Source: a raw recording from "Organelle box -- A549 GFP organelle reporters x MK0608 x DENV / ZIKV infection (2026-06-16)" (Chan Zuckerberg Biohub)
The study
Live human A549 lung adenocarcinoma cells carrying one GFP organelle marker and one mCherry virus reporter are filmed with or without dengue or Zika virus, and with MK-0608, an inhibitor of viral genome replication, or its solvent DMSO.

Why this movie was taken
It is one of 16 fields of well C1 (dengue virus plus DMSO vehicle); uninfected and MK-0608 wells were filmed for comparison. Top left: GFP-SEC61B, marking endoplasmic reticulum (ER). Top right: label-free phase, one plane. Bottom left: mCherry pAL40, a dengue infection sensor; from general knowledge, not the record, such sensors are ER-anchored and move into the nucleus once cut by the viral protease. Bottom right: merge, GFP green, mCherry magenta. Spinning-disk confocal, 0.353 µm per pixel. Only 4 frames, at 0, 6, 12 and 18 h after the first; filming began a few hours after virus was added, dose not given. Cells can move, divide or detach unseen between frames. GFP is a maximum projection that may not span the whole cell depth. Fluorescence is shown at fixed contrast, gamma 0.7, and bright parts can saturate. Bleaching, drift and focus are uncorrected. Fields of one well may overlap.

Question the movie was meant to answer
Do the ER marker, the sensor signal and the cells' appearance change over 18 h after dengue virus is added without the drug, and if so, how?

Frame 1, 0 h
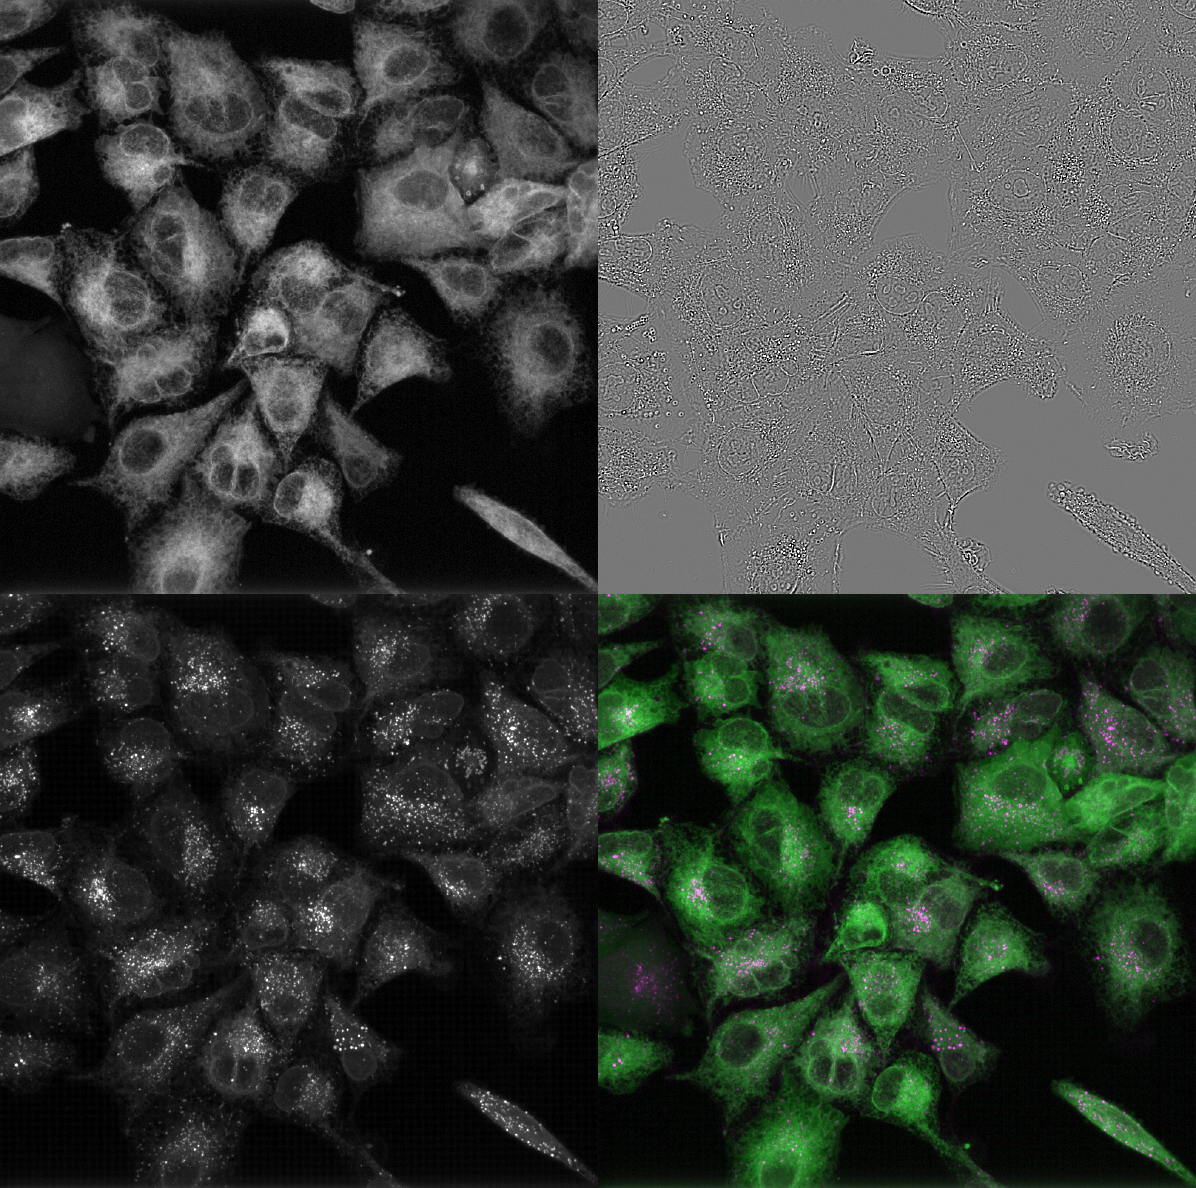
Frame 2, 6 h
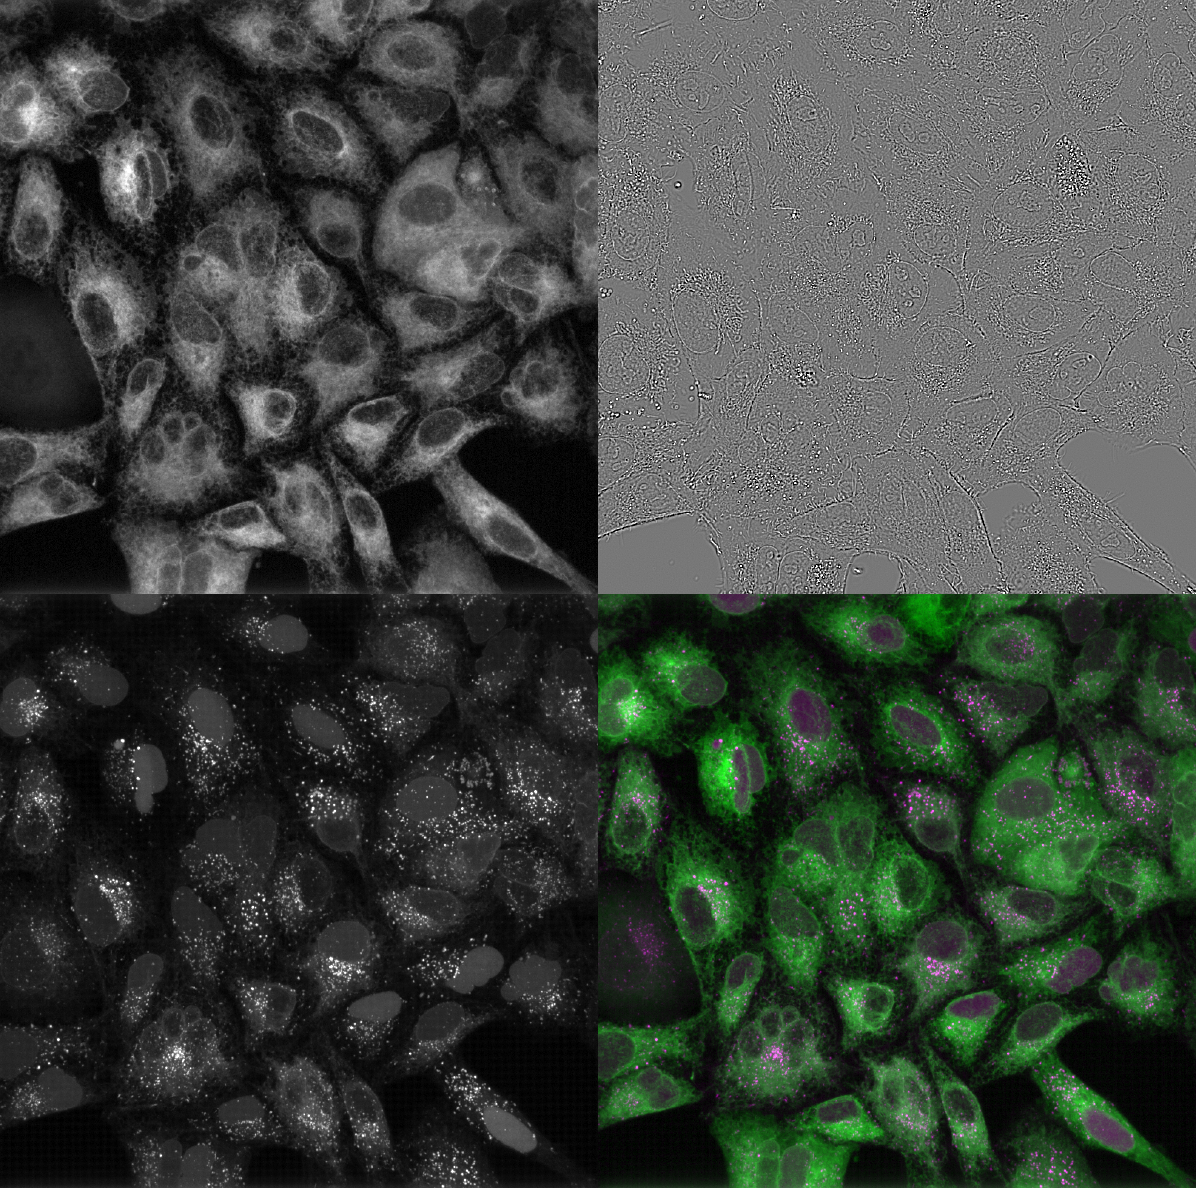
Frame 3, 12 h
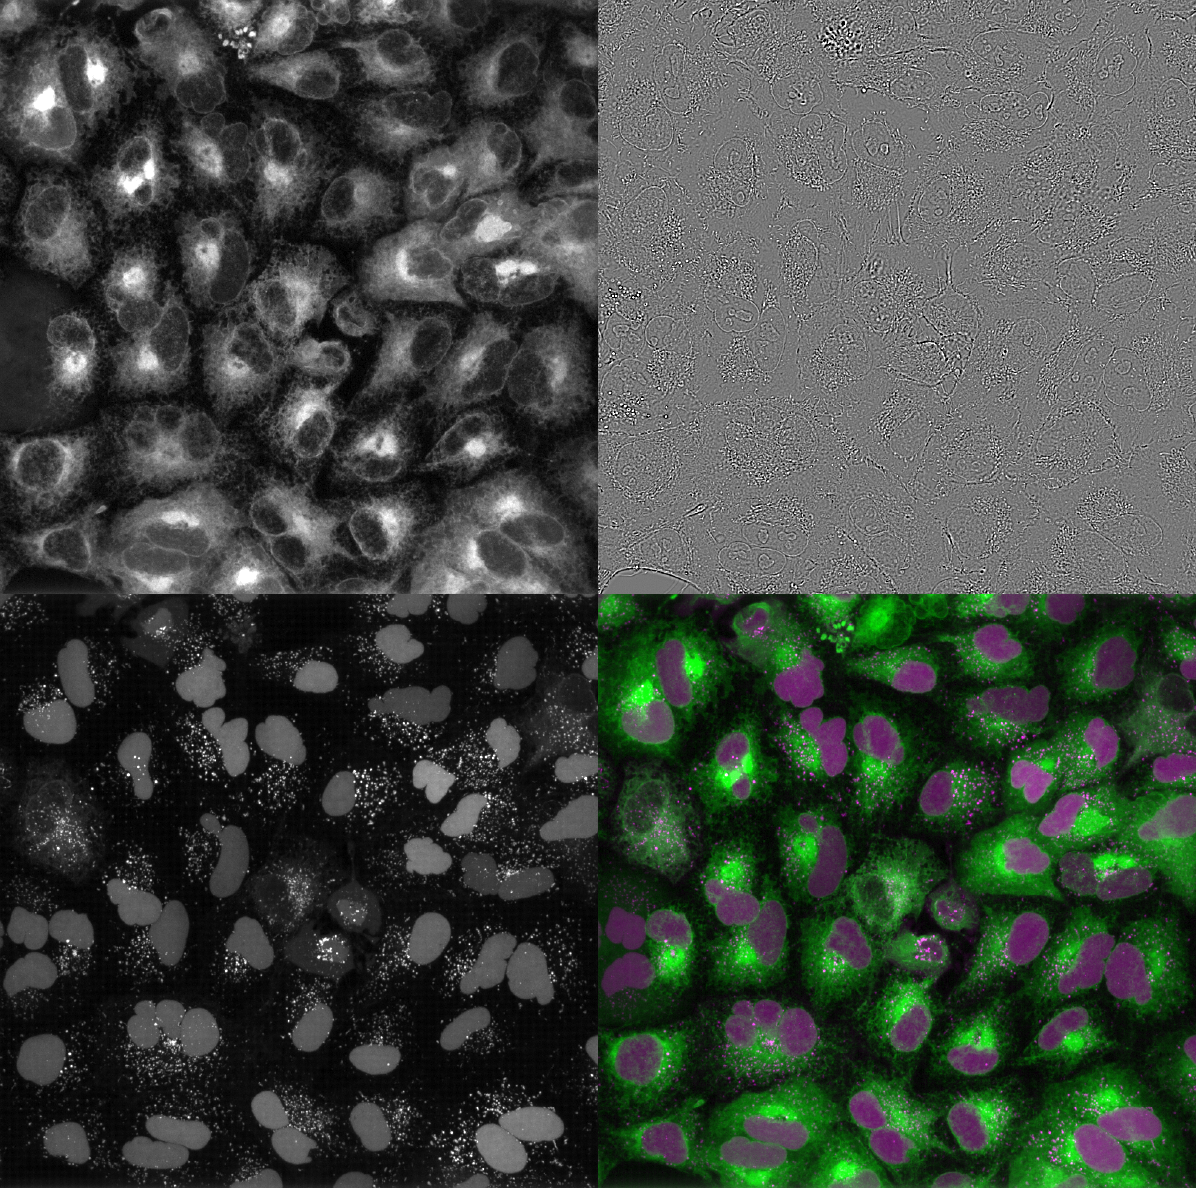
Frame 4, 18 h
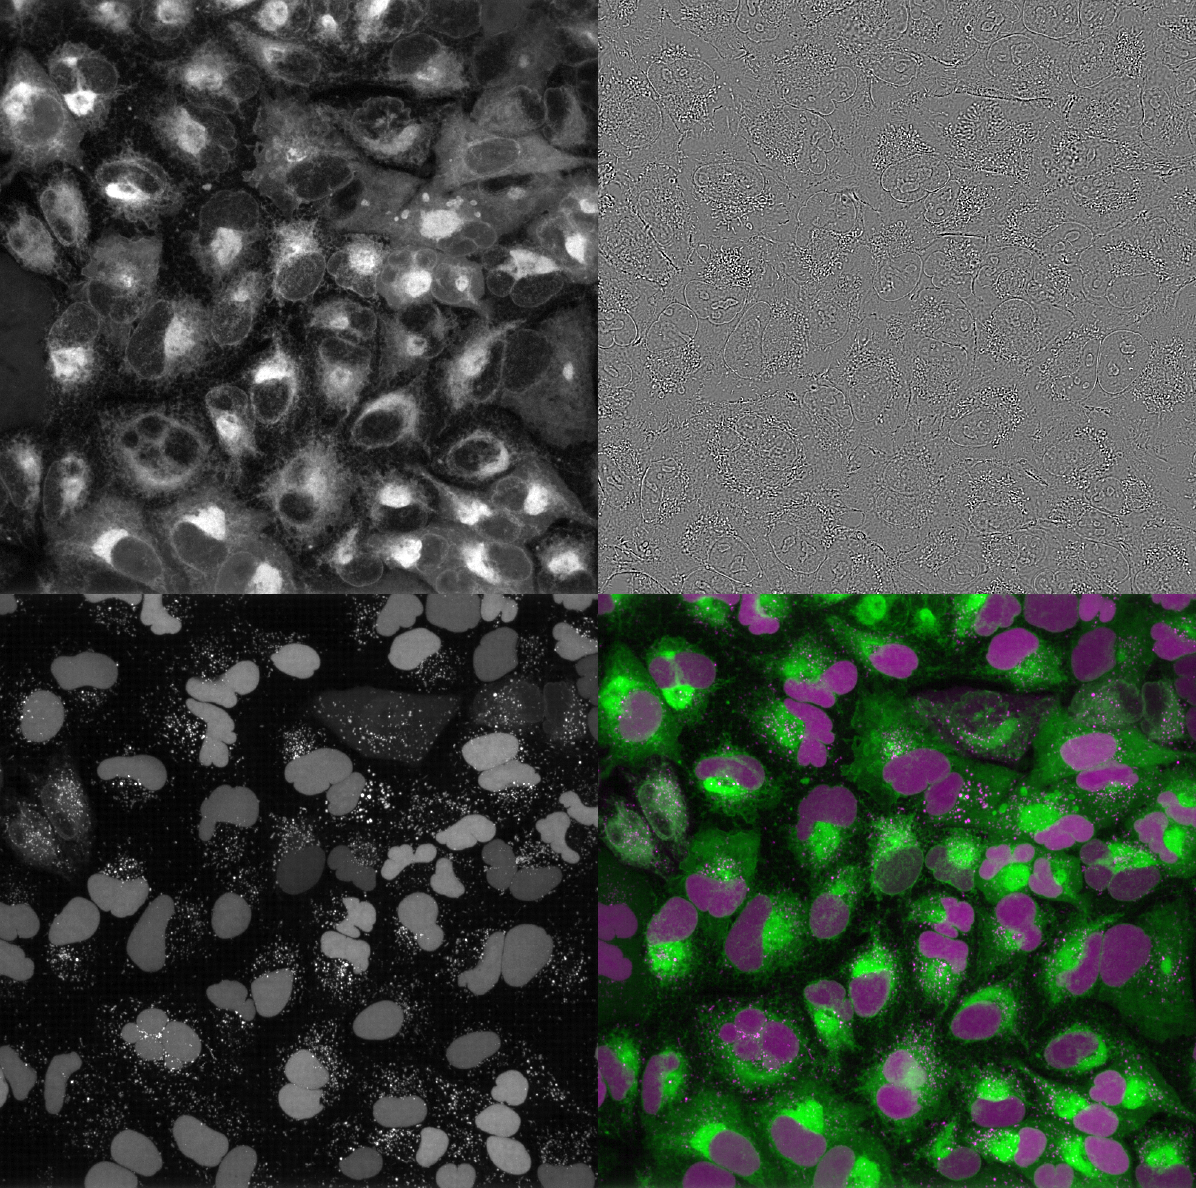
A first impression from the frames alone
Some compact ER masses surround a small SEC61B-poor core. Seen: several masses are not uniformly bright but have a dark spot or short slit inside, so they look like a ring or collar beside the nucleus. The earlier notes treated the masses as solid. Established knowledge: the juxtanuclear pocket usually holds the centrosome and Golgi. Inference: dengue-remodelled ER may pack around the centrosome or Golgi, which would also explain its position in the nuclear notch. The core could instead be a vacuole, a lipid droplet, or a virus-rich zone that excludes the Sec61 translocon. The last option would mean that SEC61B marks the shell of a replication compartment rather than its core.

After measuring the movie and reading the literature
Dengue-packed ER sometimes rings a small core
In 10 of 44 sampled dense masses from dengue-infected lung cells, the endoplasmic reticulum piled beside the nucleus shows a darker core, typically about 2 micrometres wide, in which bright grains of the infection sensor often gather; a similar ring shape has already been published for Zika and dengue viruses.

What the core is cannot be tested here: there is no centrosome, Golgi, lysosome or viral RNA marker, no single optical section and no nocodazole. What can be tested is whether the hollow masses exist, whether they go with infection, and what the one sensor channel shows inside them.

They exist. Zooms at 12 and 18 h show a spot or slit inside several dense ER masses beside sensor-positive nuclei. In shuffled crops I scored a clear core in 10 of 44 masses from three dengue fields and 0 of 24 from two uninfected fields (p = 0.011). Four uninfected crops were ambiguous, blinding was imperfect, and one crop from an unopened folder was also scored clear. The infected fields share one well. Cores were no more common at 18 h than at 12 h, and 34 of 44 masses had none. The MK-0608 field gave 0 of 12, but its sensor converts late, so it is not an infection-free control.

A strict GFP detector found 15 late dengue rings; outside them it also found 7 early dengue, 4 MK-0608 and 1 uninfected hit, which look mostly like mesh gaps where viewed. The cores are about 2.1 µm wide and hold 0.64 of the ring's GFP. Maximum projection tends to fill voids, but overlapping sheets or limited depth could shape a ring.

Inside, mCherry granules are denser than in the ring in 14 of 15 rings, about 2.3-fold, and this holds across nuclear margins. Ordinary ER gaps have half as many granules as their surroundings. Against this, loosely chosen late voids show no enrichment, late ER masses in general have a flat profile, and one clear ring has fewer granules in its core. The best inference is that remodelled ER packs around the pericentrosomal zone, where endolysosomes or sensor aggregates collect; a vacuole, a droplet or a Sec61-excluding viral zone remain possible.

The record reports no such structure and has no paper. PMC8699624 does: Zika makes a toroidal ER compartment beside a bean-shaped nucleus, with centrosome, microtubules and some Golgi in the core, and the toroid is lost without centrosomes or microtubules. It states that dengue virus 2 forms similar toroids. Toroids vary among strains and viruses, and Zika and West Nile vesicles gather at the microtubule-organising centre in A549.

So the observation is confirmed, the centrosome/Golgi reading is plausible but untested, and the phenomenon is known. What remains new is a live A549 dengue example and sensor granules in most strict cores, from one well. LAMP1 or CD63, pericentrin and z-stacks in independent wells would settle it.

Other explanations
1. Aggresome-like or lysosome cluster excluding ER at the centrosome (about 17% as a distinct cause; overlaps with the best one). For: granules in 14 of 15 cores; WNV and ZIKV replication vesicles gather at the MTOC with aggresome markers in A549. Against or untested: no ubiquitin, vimentin or lysosome marker.
2. Vacuole or lipid droplet (about 6%). For: phase deviation slightly higher in cores (1.19-fold, p = 0.002), one plane, and granules could cause it. Against: irregular, partly dark, granule-filled.
3. Virus-rich zone excluding Sec61 (about 4%). For: ZIKV dsRNA lies in an internal subcompartment close to the core. Against: that core holds centrosome, microtubules and Golgi. Untestable here.
4. ER mesh gap, nuclear lobe or projection effect (about 3% for the clear rings; explains many loose hits). For: ambiguous voids in 4 of 24 uninfected crops. Against: 10/44 against 0/24 clear cores, and opposite granule content.

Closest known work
PMC8699624 (opened): nearest. ZIKV condenses ER into a juxtanuclear toroidal viroplasm (60% of infected SNB19 cells at 24 h, 19% spherical), with a bean-shaped nucleus; the core holds centrosome, microtubules and some Golgi; the toroid is lost without centrosomes or microtubules; dsRNA is close to the core; CD63 is cited at the core. The text states that DENV-2 forms similar toroids (Fig. 1f,g; mature at 48 h). Left as new here: live SEC61B in dengue-infected A549, 12-18 h after filming began, and sensor granules in most strict cores.
PMC13517270 (opened at passages): ZIKV toroid 96% of the time; NS3 alone mostly spheres; of MR-ZIKV, PR-ZIKV and YFV only MR-ZIKV consistently toroidal. Dengue not compared there.
PMC13288479 (opened at passages): WNV and ZIKV in A549, replication vesicles and modified ER at the MTOC as an aggresome in a vimentin cage; no ring core found in passages read.
PMC10754076 (opened at passages): ZIKV and DENV concentrate ER in perinuclear main compartments, reported microtubule-independent; no ring core found in passages read.
PMC9640912 (opened at passages): dengue ER reporter; perinuclear ER signal rises with the nuclear reporter; no ring found in passages read.
PMC8265634 (not opened; a check listing): ZIKV and tetraspanin pathways.

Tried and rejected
First detector (any void near an ER peak) did not separate infected from control fields. The loose ring detector was mixed and showed no late granule enrichment (n = 73, 0.86, p = 0.99). Core persistence from 12 to 18 h was not tracked (6 h gaps, moving cells). Saturation was rejected. The field-overlap test gave inconsistent shifts. D_1_2 proved not to be an infection-free control: its sensor-positive nuclear area rises from 0.044 at 12 h to 0.190 at 18 h, near the DENV fields' 0.185-0.243, against 0.046-0.047 in uninfected fields at 18 h; it is delayed conversion with little compaction. Crops from unopened cached folders were dropped.

